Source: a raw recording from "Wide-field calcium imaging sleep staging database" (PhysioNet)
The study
A collection of GCaMP recordings from 12 mice at 16.81 Hz, in 10 s epochs scored by the authors as wake, NREM sleep, REM sleep or artefact. The name suggests a resource for sleep staging from calcium images.

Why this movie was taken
It is one minute of one recording of mouse Ms4, picked by the record's compilers to hold a change of state if there was one, not for what it shows; it may be uneventful. Authors' scores for successive 10 s epochs: awake, awake, awake, NREM sleep, awake, awake. No stimulus is mentioned. Live widefield view of the whole dorsal cortex, front apparently up; single cells are not resolved. Grey level is the processed GCaMP calcium signal: mid-grey baseline, white +1.1%, black -1.1%; outside the brain is black. The whole-brain mean appears to have been removed, so shared slow waves are hidden and regions can look opposed. 504 frames cover 0 to 60 s (about 0.12 s apart), each the mean of 2, enlarged 4-fold. One contrast throughout, set for this movie alone. Scale, exact GCaMP line and how state was scored are not given.

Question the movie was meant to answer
Does the spatial pattern or timing of cortical calcium activity differ between epochs scored awake and NREM sleep, and if so, where and when?

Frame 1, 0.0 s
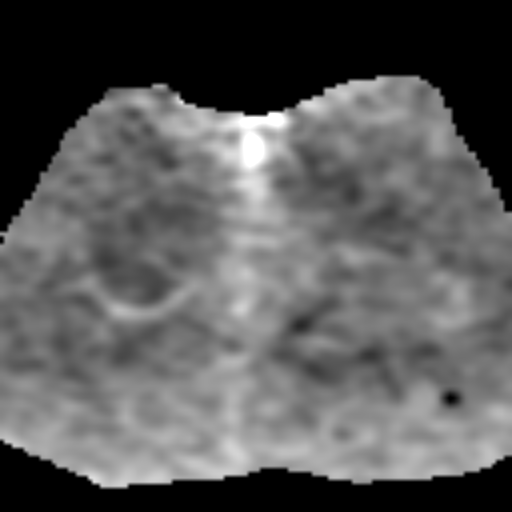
This is the dorsal cortex of a living mouse, both hemispheres seen from above: motor areas toward the front, somatosensory areas further back and to the sides, retrosplenial cortex along the posterior midline and visual areas at the rear. Calcium enters neurons as they fire and receive input, so GCaMP reports the pooled activity of many cells and their processes. Callosal and thalamic connections normally make matching areas of the two hemispheres rise and fall together. In other work, acetylcholine and noradrenaline keep the waking cortex depolarised and desynchronised, whereas in NREM sleep neurons alternate between active and silent states, producing slow waves that travel across the cortex. The recording asks whether regional patterns change around the one NREM epoch.

The mouse is scored awake now. Activity is only modestly uneven: motor and somatosensory territory in both hemispheres sits slightly below the whole-brain mean, while posterior cortex sits slightly above it, with no discrete wave in this single frame. With the mean removed, "below" need not mean silent. The strongest signal, at the frontal midline, lies where large veins converge, so blood volume or movement may contribute alongside medial frontal neurons. The sharp arc and small dark spot probably follow vessels or surface features rather than functional areas.

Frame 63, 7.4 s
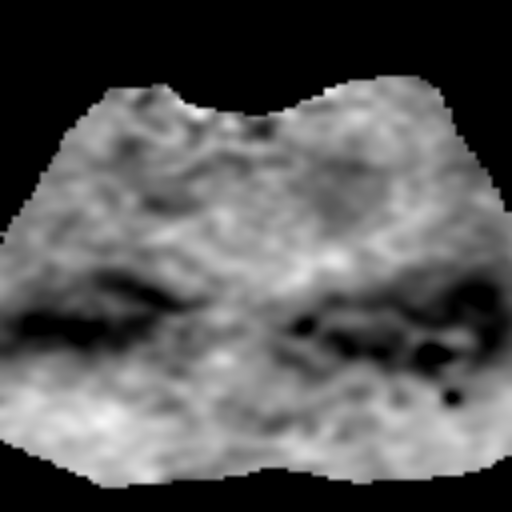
The cortex shifts between patterns within seconds while still scored awake. A bilateral band across posterior somatosensory and parietal cortex dips below the whole-brain mean near 1.2 s, recovers by 3.7 s, then falls more deeply. This second fall is strongest at the lateral edges at 6.2 s and reaches toward the midline in both hemispheres by 7.4 s, sparing the midline itself, while visual cortex sits above the mean. The near-mirror layout fits callosal and shared thalamic or neuromodulatory drive, perhaps with changing whisking or posture, though behaviour was not recorded here. It could equally be somatosensory cortex rising less than its neighbours, and the beaded, vessel-like texture leaves residual blood-volume change or movement possible.

The frontal midline signal fades, returns at 4.9 s along the midline with branches and the same posterior arc, then fades again, which strengthens the venous reading. So strong regional contrast alone cannot mark NREM sleep.

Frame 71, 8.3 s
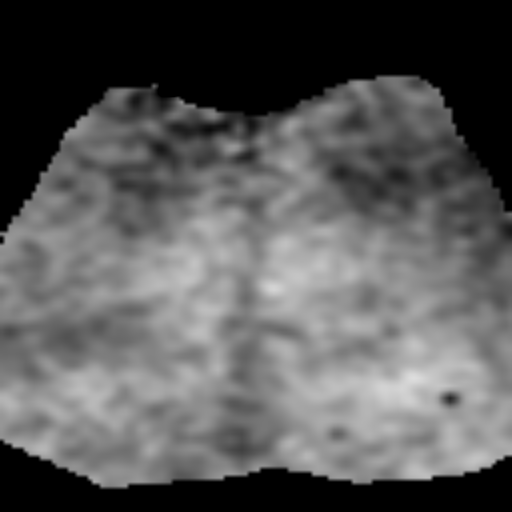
Somatosensory and parietal cortex return toward the whole-brain mean in under a second, still within an epoch scored awake. The low band weakens in both hemispheres from 7.5 s and is nearly gone by 8.3 s, leaving a faint remnant in the hemisphere opposite the small fixed dark spot. It fades largely in place rather than sweeping across the cortex, as expected if shared thalamic, callosal or neuromodulatory input restores activity in both hemispheres together.

On the spotted side, thin vessel-like threads outlast the broad dip, so blood volume or movement probably shaped part of it, although such a quick recovery suits neuronal calcium better than a slow vascular response alone.

By 8.2 to 8.3 s, frontal motor areas of both hemispheres sit below the mean, and the midline is slightly low. Motor neurons may be quietening as sensory areas recover, but mean removal could create some of this opposition, so it does not show activity passing forward.

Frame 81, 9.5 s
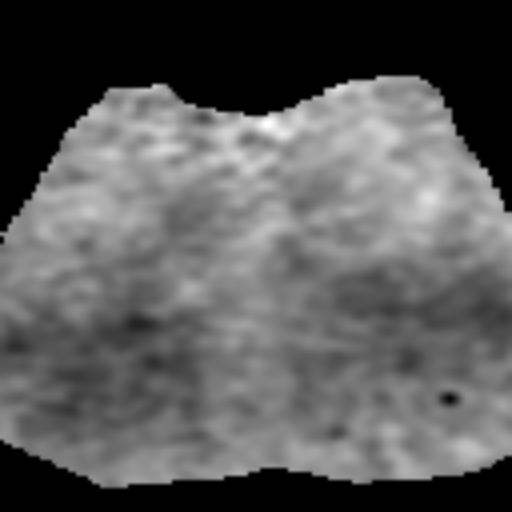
The cortex alternates between two front-back patterns in under a second, still in the epoch scored awake. Frontal motor areas of both hemispheres come back to about the mean by 8.6 s as the somatosensory-parietal band dips, fall again at 8.9 s while posterior cortex rises, and end above the mean at 9.5 s with the band low once more. The recovery at 8.3 s was therefore brief, probably one phase of this alternation rather than a lasting restoration of activity.

The two frontal lows are about 0.6 s apart, a delta-like pace, but two cycles do not establish a rhythm. Shared thalamic and callosal drive could produce this bilateral switching, though mean removal may exaggerate the opposition, and breathing or an aliased heartbeat could contribute. The last low is lopsided: opposite the spotted side it reaches into visual cortex, whereas on the spotted side it lies further forward, so the hemispheres are only loosely matched. None of this by itself indicates sleep.

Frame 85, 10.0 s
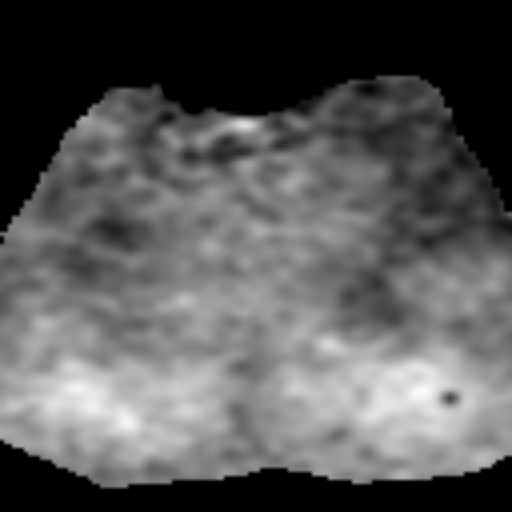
The posterior low breaks up, then visual cortex rises in both hemispheres as lateral frontal cortex falls, most deeply on the spotted side. From 9.5 to 9.8 s the low shifts forward and toward the midline into somatosensory-motor territory, sparing the midline itself. By 9.9 s it is concentrated in a somatosensory patch on the spotted side, with weaker traces opposite.

The main reversal appears between 9.9 and 10.0 s. Shared thalamic or arousal-related drive could raise both visual cortices that fast, but GCaMP usually decays too slowly for so sharp a frontal fall, so mean removal probably contributes. This is also the boundary between two epochs, and separate processing of each could create a step. The frontal edge was already dimming, and the patch partly persists, so some continuity remains.

The next frontal low comes about 1.1 s after the last, which weakens the suggested 0.6 s pace. Both epochs are scored awake, so this marks no sleep onset.

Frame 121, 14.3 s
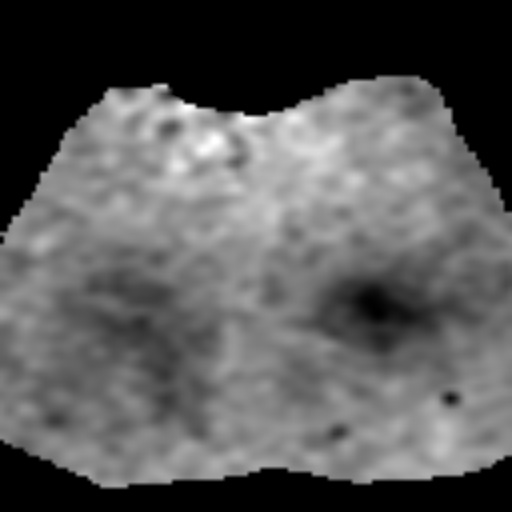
The cortex keeps switching between front-low and back-low patterns while scored awake, now ending with a pair of somatosensory lows that briefly turns lopsided. Visual cortex stays above the whole-brain mean and lateral frontal cortex below it through 11.5 s. At 12.2 s somatosensory cortex is raised on both sides, while visual cortex opposite the spotted side is low. The front-low pattern returns more strongly at 12.9 s, deepest on the spotted side, then is gone by 13.6 s. Because it recurs mid-epoch, an epoch-boundary step is a less likely source of the pattern itself at 10.0 s.

From about 13.8 s somatosensory-parietal cortex falls in both hemispheres as a mirror pair, about equally deep at 14.2 s. By 14.3 s the patch on the spotted side is far deeper, where a low sat at 10.0 s, while its counterpart eases and spreads back toward visual cortex. The two sides therefore fall together and part only within the last 0.1 to 0.2 s, which suggests shared drive first, with local circuits or one-sided sensory input setting how quickly each side recovers. Local silent periods are known in awake, sleep-deprived rats, but calling this one would be a guess.

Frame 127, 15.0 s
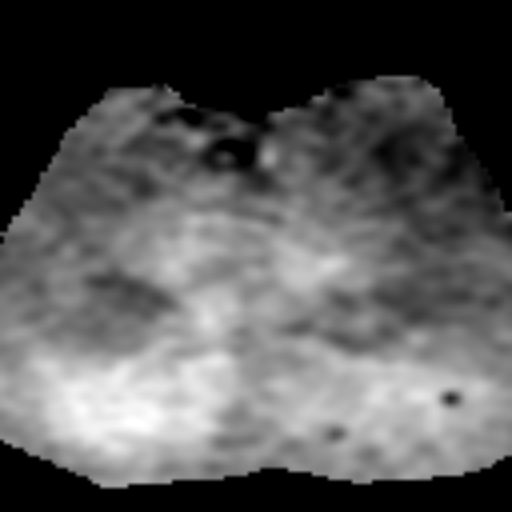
The cortex swings from front-high to back-high in about 0.4 s, still mid-epoch and scored awake. Frontal motor areas rise to 14.6 s, most on the spotted side. Visual cortex regains the mean by 14.7 s, then climbs well above it by 14.9 s, more strongly opposite the spotted side, while lateral frontal cortex falls, deepest on the spotted side. The raised territory retreats backward and toward the midline, reaching medial motor-parietal cortex by 15.0 s. This could be activity travelling backward, or simply the frontal fall eroding its front edge. The graded order fits a real shift better than a processing step, although mean removal still exaggerates the opposition.

The somatosensory low eases from its 14.3 s peak and becomes a mirror pair by 14.7 s, fading by 15.0 s. Its lopsidedness was therefore brief, probably a local imbalance on shared thalamic or callosal drive. The frontal midline's abrupt ringed darkening at 15.0 s looks like vessel or movement signal.

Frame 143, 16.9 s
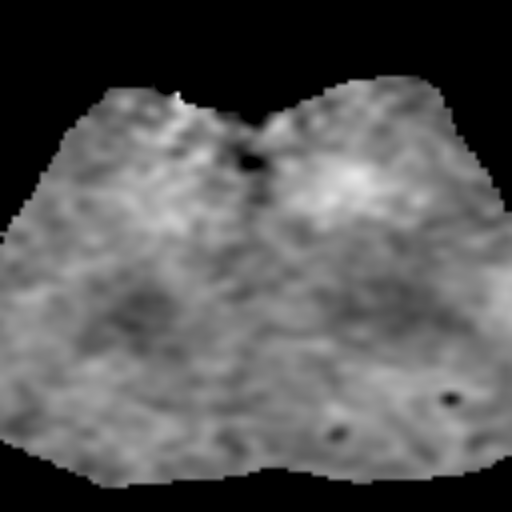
The cortex makes one more front-back swing, then settles into a weaker, more focal pattern, still scored awake. Visual cortex loses its lead and a compact motor patch rises at 15.6 s, more strongly on the spotted side, while somatosensory cortex dips as a mirror pair. By 16.0 s this has reversed, with frontal cortex low and lateral visual cortex high. The contrast then flattens, and by 16.9 s the motor patch is back in the same place with a weaker partner opposite.

The somatosensory pair persists from 16.3 to 16.9 s, its deeper side varying, so shared thalamic or callosal drive with fluctuating local balance remains the likeliest account. Recurrence at fixed sites suggests areas switching in place more than a wave passing through. Motor and somatosensory areas are strongly connected and often coactive in other work, so their opposition may partly reflect mean removal. The low line along the midline at 16.0 s follows the course of the sagittal sinus, suggesting blood or movement.

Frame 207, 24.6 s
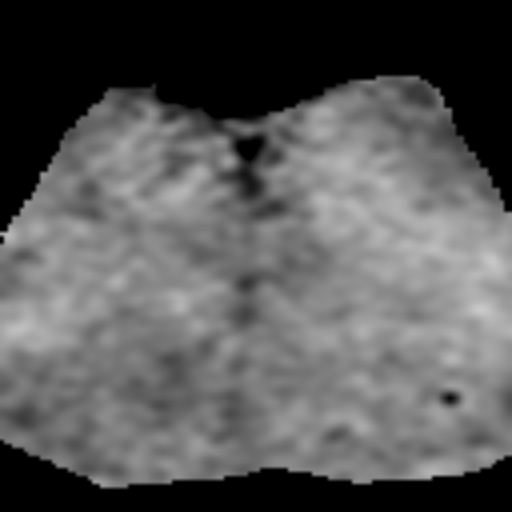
The cortex keeps swinging between the same two patterns, still scored awake, with flatter intervals between. Motor cortex is raised on both sides at 17.7 s over a low somatosensory-parietal mirror pair. Visual cortex then rises at 17.9 s and again at 18.4 s, most opposite the spotted side, with the pair low between them at 18.3 s. The pair is gone by 19.4 s, when parietal cortex sits above the mean and lateral frontal cortex on the spotted side below it. Contrast stays modest from then until 23 s, apart from motor rises near 20.5 s.

The strongest swing comes near the end. By 23.3 s most of the spotted side's frontal-motor cortex is high, with a smaller patch opposite, while somatosensory cortex is low mainly on that opposite side. By 23.9 s this has reversed: frontal-motor cortex is low on both sides, and visual cortex is high, about twice as strongly opposite the spotted side. Matching sites but unequal strength support shared thalamic or callosal drive with local weighting. One-sided movement or sensory input could add the imbalance, but that is a guess.

By 24.6 s contrast has weakened again and only lateral somatosensory edges are mildly raised. The dark midline from 22 s, deepest at 23.9 to 24.1 s, again suggests sinus blood or movement. This flattening is not evidence of sleep, since similar lulls came earlier and mean removal hides shared slow waves.

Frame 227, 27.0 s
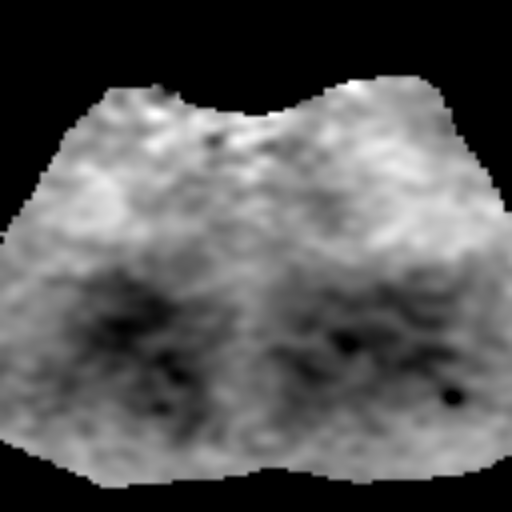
The cortex leaves its lull and, still scored awake, returns to the front-high, back-low pattern at unusually strong contrast. Weak lows appear first in medial motor-somatosensory cortex at 25.4 s, and posterior cortex opposite the spotted side dips at 25.8 s. A faint bilateral somatosensory-parietal low follows at 26.1 s, then eases by 26.6 s. Within the next 0.4 s both posterior territories fall steeply, sparing the midline and rearmost visual cortex, while lateral frontal and anterior somatosensory cortex rises on both sides.

This fast, nearly symmetrical change fits shared thalamic or callosal drive, probably a frontal burst of activity with mean removal deepening the posterior low. Dark threads on the spotted side suggest some blood-volume or movement signal too. Drowsiness before the NREM epoch at 30 s is possible, but the similar pattern at 7.4 s shows this layout is not specific to sleep onset.

The frontal midline flips from dark to bright by 25.8 s, before the cortical swing, so it probably follows a separate venous or movement source.

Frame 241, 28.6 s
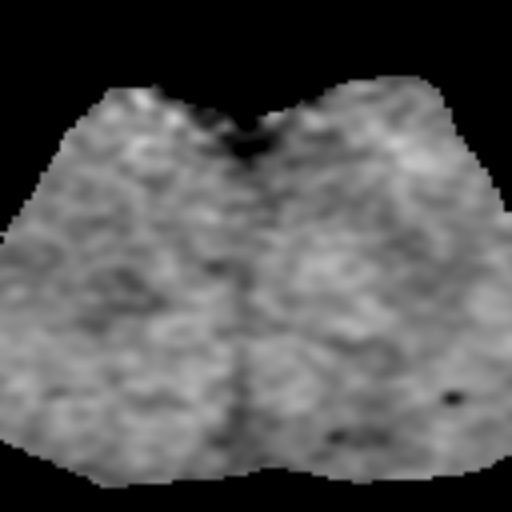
Somatosensory-parietal cortex stays low for about 1.4 s while its partner regions change, then the pattern flattens, still in the last epoch scored awake before NREM. The frontal elevation has gone by 27.3 s, yet the low persists on both sides as lateral visual cortex rises, strongly opposite the spotted side and more weakly on the spotted side. Frontal-motor cortex then returns at about half its earlier height from 27.7 to 28.2 s. The low eases at 27.9 s, redeepens in both hemispheres at 28.1 s, and visual cortex opposite the spotted side peaks a second time at 28.3 s, before all of it is nearly flat at 28.6 s.

Because the low holds with frontal cortex at the mean (27.3 to 27.5 s) as well as above it, a frontal burst plus mean removal does not explain it alone; reduced somatosensory drive, probably shared through thalamic or callosal pathways, is more likely. The uneven visual rises suggest local activation, though their cause is unknown. Drowsiness remains possible, but this flattening resembles earlier waking lulls. The frontal midline and sinus line darken at 28.6 s as cortical contrast fades, again suggesting a separate blood or movement signal.

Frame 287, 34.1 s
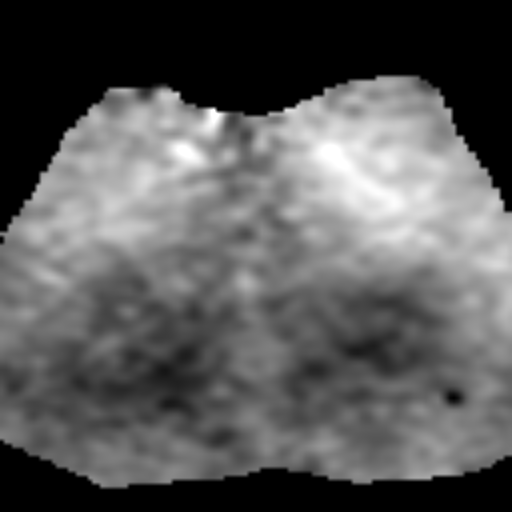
The cortex enters the epoch scored NREM (from 30 s) still using the front-back patterns seen in waking. The somatosensory mirror pair is low again by 28.9 s, so the flattening at 28.6 s was momentary, and it stays low, with one easing, to about 30.3 s. Both visual cortices rise at 29.5 s with frontal cortex low, fall back by 29.8 s, then rise again to strong bands at 30.4 and 31.0 s. The same swing therefore occurs on each side of the scoring boundary, and no step marks 30 s.

At 31.7 s this reverses into a strong frontal-motor rise, most on the spotted side, with the mirror pair low. Contrast then drops: the posterior low is broader opposite the spotted side at 32.3 s, and a weak front-low pattern with raised visual cortex follows at 33.2 s.

By 34.1 s the front is strongly high again on both sides, most on the spotted side, and somatosensory-parietal cortex is low. In other work human sleep slow oscillations arise most often frontally and travel backward (PMC2762602). Here the posterior low appears first in parietal-visual cortex at 33.9 s and extends forward into somatosensory cortex by 34.1 s, so it does not look like one sweeping backward, though mean removal hides any shared wave. The pattern also resembles 27.0 s in waking. So far, neither layout nor strength clearly separates the states.

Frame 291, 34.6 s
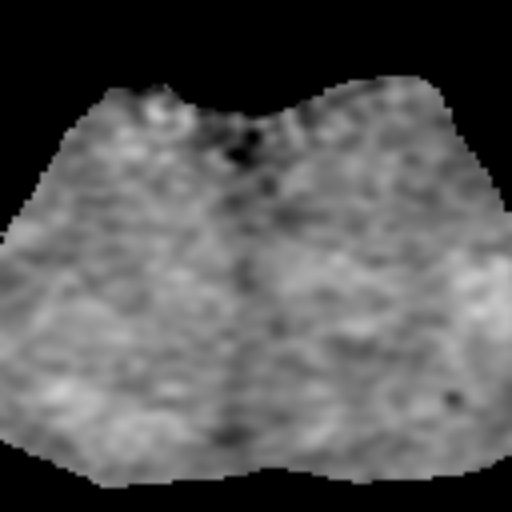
The front-high, back-low pattern collapses within about 0.5 s, in the middle of the epoch scored NREM. The frontal elevation shrinks toward the lateral frontal cortex by 34.2 s and fades over the next 0.3 s, longest on the spotted side. The posterior low first spreads slightly forward, deepening in somatosensory cortex at 34.2 s just as visual cortex eases. Visual cortex then dips again while somatosensory cortex recovers to the mean, leaving only a faint bilateral band in rear parietal-visual cortex at 34.5 s, and by 34.6 s both are slightly above the mean.

Somatosensory cortex therefore settles about 0.1 s before visual cortex, but visual cortex had already started to recover first. This is not a clean front-to-back wave of the kind seen in delta activity of anaesthetised mice, which spreads from frontal somatomotor to visuoparietal cortex (PMC5648115), and frontal GCaMP decay with mean removal could also even out the regions. The waking swing at 15.0 s was as fast, so speed does not separate the states. The frontal midline and sinus line darken again as cortical contrast fades, as at 28.6 s, probably reflecting blood or movement.

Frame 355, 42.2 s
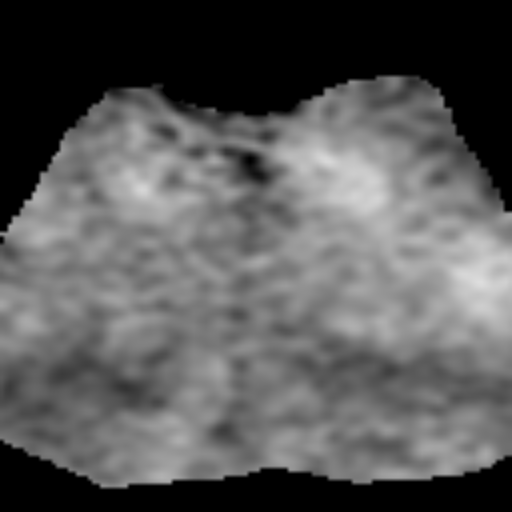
The cortex completes the NREM epoch and passes into the one scored awake (from 40 s) while reusing its waking patterns. Frontal-motor cortex rises on both sides at 35.7 s and is still raised at 35.9 s with parietal cortex low, deeper on the spotted side. By 37.1 s lateral visual patches have risen in both hemispheres, and at 38.4 s the raised visual territory lies more medially as the somatosensory mirror pair falls. Frontal cortex is high again at 38.8 s and visual cortex at 39.2 s, so front and back keep trading places within half a second. Between swings somatosensory cortex hovers near the mean, no longer held low as it was at 27 to 30 s.

Opposite the spotted side, visual cortex is low from 39.6 s, much as at 12.2 s in waking, and lateral somatosensory cortex at 40.9 s. At 41.2 s, just over a second into the waking epoch, frontal-motor cortex on the spotted side rises as high as at 34.1 s, with posterior cortex low. By 42.2 s a weaker front-high, back-low pattern has returned, with lateral somatosensory cortex on the spotted side now among the raised areas. Shared thalamic or callosal drive with fluctuating local weighting still fits.

No distinct awakening pattern or step appears at 40 s, though mean removal could hide a global arousal change. The "fixed" dark spot fades near 39 s and partly returns by 40.5 s, so it probably reflects vessel or movement signal of varying strength.

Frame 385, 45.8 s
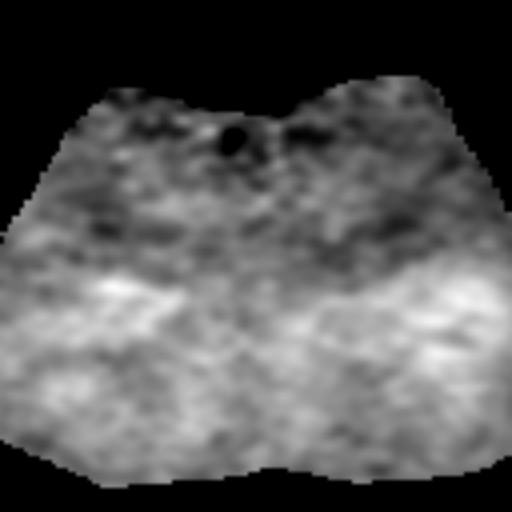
Scored awake again, the cortex now brings somatosensory-parietal territory above the whole-brain mean in both hemispheres, where a mirror pair of lows has been more usual. The rise is gradual: the spotted side leads from about 41.5 s, the other side joins by 42.5 s, and the band is strong on both sides by 44.7 s. The front-high, back-low pattern lasts to 42.8 s. At 43.4 s visual cortex has briefly risen, most in a medial patch beside the midline opposite the spotted side, as lateral frontal cortex falls. Visual cortex on that side is low again through most of 44.0 to 45.6 s and rises with its partner by 45.8 s, while the band varies in strength but never drops to the mean.

A climb over two to three seconds, slower than the front-back swings, suggests sustained thalamic, sensory or neuromodulatory drive. Touch, whisking or posture change after waking is a guess, and slow blood-volume change is possible. A milder version at 12.2 s shows the layout is not unique to awakening. From 45.2 to 45.6 s motor cortex on the spotted side is raised together with the band, so their earlier opposition is not obligatory; by 45.8 s that motor rise has gone.

The sinus line is dark at 44.6 s despite strong cortical contrast, which weakens my earlier link between its darkening and fading contrast.

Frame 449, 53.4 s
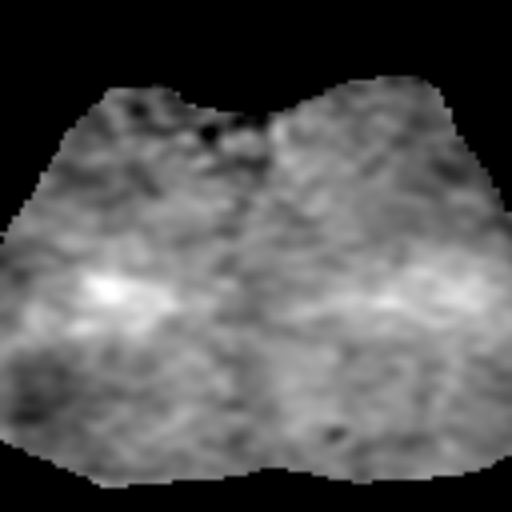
Somatosensory-parietal cortex now holds above the whole-brain mean in both hemispheres without a break through 53.4 s, as it has since about 42.5 s. It averages about 0.5% above the mean opposite the spotted side and 0.4% on the spotted side. It sits where the mirror pair of lows used to form, and it crosses the 50 s boundary between two waking epochs without a step. This persistence contrasts with the earlier switching and suggests sustained thalamic or sensory drive. In other mice somatosensory cortex shows the largest calcium activation during steady walking compared with rest (PMC10120783), but behaviour is unknown here. Slow blood-volume change could contribute.

Other areas keep fluctuating around it. Motor cortex on the spotted side rises strongly at 47.1 s, together with the band, and is gone by 48.3 s. Visual cortex falls at 47.1 s, more deeply opposite the spotted side, where a lateral low returns at 53.4 s. The opposite hemisphere's somatosensory patch stays compact, while its counterpart's peak shifts between lateral and medial sites, suggesting shared drive with local weighting. The sustained band separates two periods of waking, not waking from NREM.

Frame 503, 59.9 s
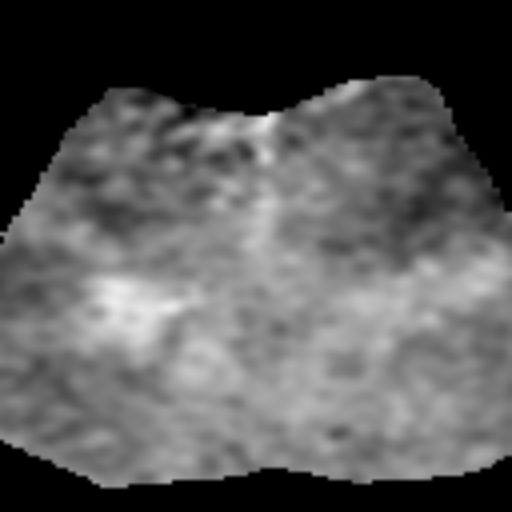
Somatosensory-parietal cortex stays above the whole-brain mean in both hemispheres to the end of the waking epoch, about 17 s in all, while other areas keep switching. The band weakens as contrast flattens at 56.7 s and nearly vanishes for an instant at 59.6 s, down to the mean on the spotted side, but it never reverses and is back by 59.9 s. Lateral frontal cortex is raised at 54.5 s, mainly on the spotted side, and low at 55.6 s and, more deeply, at 57.7 and 58.2 s, when visual cortex also rises strongly, most opposite the spotted side. By 58.7 s frontal-motor cortex on the spotted side is high, and it is low again at 59.9 s. Because the band survives both frontal phases, mean removal against frontal cortex cannot explain it alone; sustained thalamic or sensory drive beneath faster shared switching is more likely. Its steadiness still leaves slow blood-volume change possible.

Over the minute, the clearest change is this late waking band. The single NREM epoch reused waking layouts and showed no distinctive layout or speed, but with global waves removed and only one epoch, a real state difference could be hidden.

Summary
GCaMP pools calcium from many cortical neurons. Shared thalamic, callosal and neuromodulatory input probably couples matching areas of the two hemispheres, while local circuits set each side's strength.

During waking (0 to 30 s), frontal-motor and posterior cortex repeatedly traded places above and below the whole-brain mean, sometimes within half a second (10.0, 15.0, 23.9 s). A somatosensory-parietal mirror pair of lows recurred at fixed sites (7.4, 14.2, 16.9, 18.3 s), briefly lopsided (14.3 s), with flatter lulls between (24.6 s). A strong front-high, back-low pattern came at 27.0 s, and the somatosensory low outlasted it, with breaks, to about 30.3 s.

The NREM epoch (30 to 40 s) reused these layouts: visual cortex high at 30.4 and 31.0 s, frontal cortex high at 31.7 and 34.1 s, then collapse by 34.6 s and further swings to 39.2 s. After scored waking resumed, frontal cortex on the spotted side rose strongly once more (41.2 s). Somatosensory-parietal cortex then climbed above the mean on both sides from 42.5 s and stayed there to the end while frontal and visual areas kept switching. Midline signals probably included blood or movement.

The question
The movie answers this only partly. No layout, strength or switching speed was peculiar to the NREM epoch: its front-high pattern at 34.1 s resembles waking at 27.0 s, its visual rise at 30.4 s resembles 10.0 s and a separate rise at 29.5 s, and its fast collapse by 34.6 s matches the waking swing at 15.0 s. Front-back swing size and speed in NREM fell within the range of the five waking epochs. Strong frontal-motor rises on the spotted side were somewhat more frequent in NREM (four above 0.5%, against none to two per waking epoch), but the highest came in waking at 41.2 s. The clearest change, the somatosensory-parietal band from 42.5 to 60 s, separates early from late waking; on average this territory lay about 0.2% below the mean in early waking, close to it in NREM and about 0.4% above it after 44 s. This does not show that the states are alike: there is one NREM epoch, and mean removal could hide shared slow waves and global arousal changes.

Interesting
1. Somatosensory-parietal cortex climbed over two to three seconds and stayed high from 42.5 s to the end, through both frontal phases. This could reflect sustained sensory or thalamic drive, perhaps from movement. I am sure of the band, unsure of its cause. Face and body video, with haemodynamic correction and the mean retained, would test it.

2. Matching areas changed together but unequally: the somatosensory lows were equally deep at 14.2 s, much deeper on one side at 14.3 s, then near equal again by 14.7 s. Local circuits or one-sided input may modulate shared drive. I am moderately sure. Tracking whisking on each side, and silencing callosal input reversibly, would separate these.

3. During NREM the quick fluctuations of somatosensory cortex tended to precede those of visual cortex by roughly 0.1 s, whereas in most waking epochs they did not. This could hint at front-to-back travel, but the correlation is weak, the collapse at 34.2 to 34.6 s was not a clean wave, and another recording of this mouse with three NREM epochs showed no such consistent order. Confidence is low. Unsubtracted data with simultaneous EEG or multi-site electrodes, compared across many NREM and waking epochs, would test it.

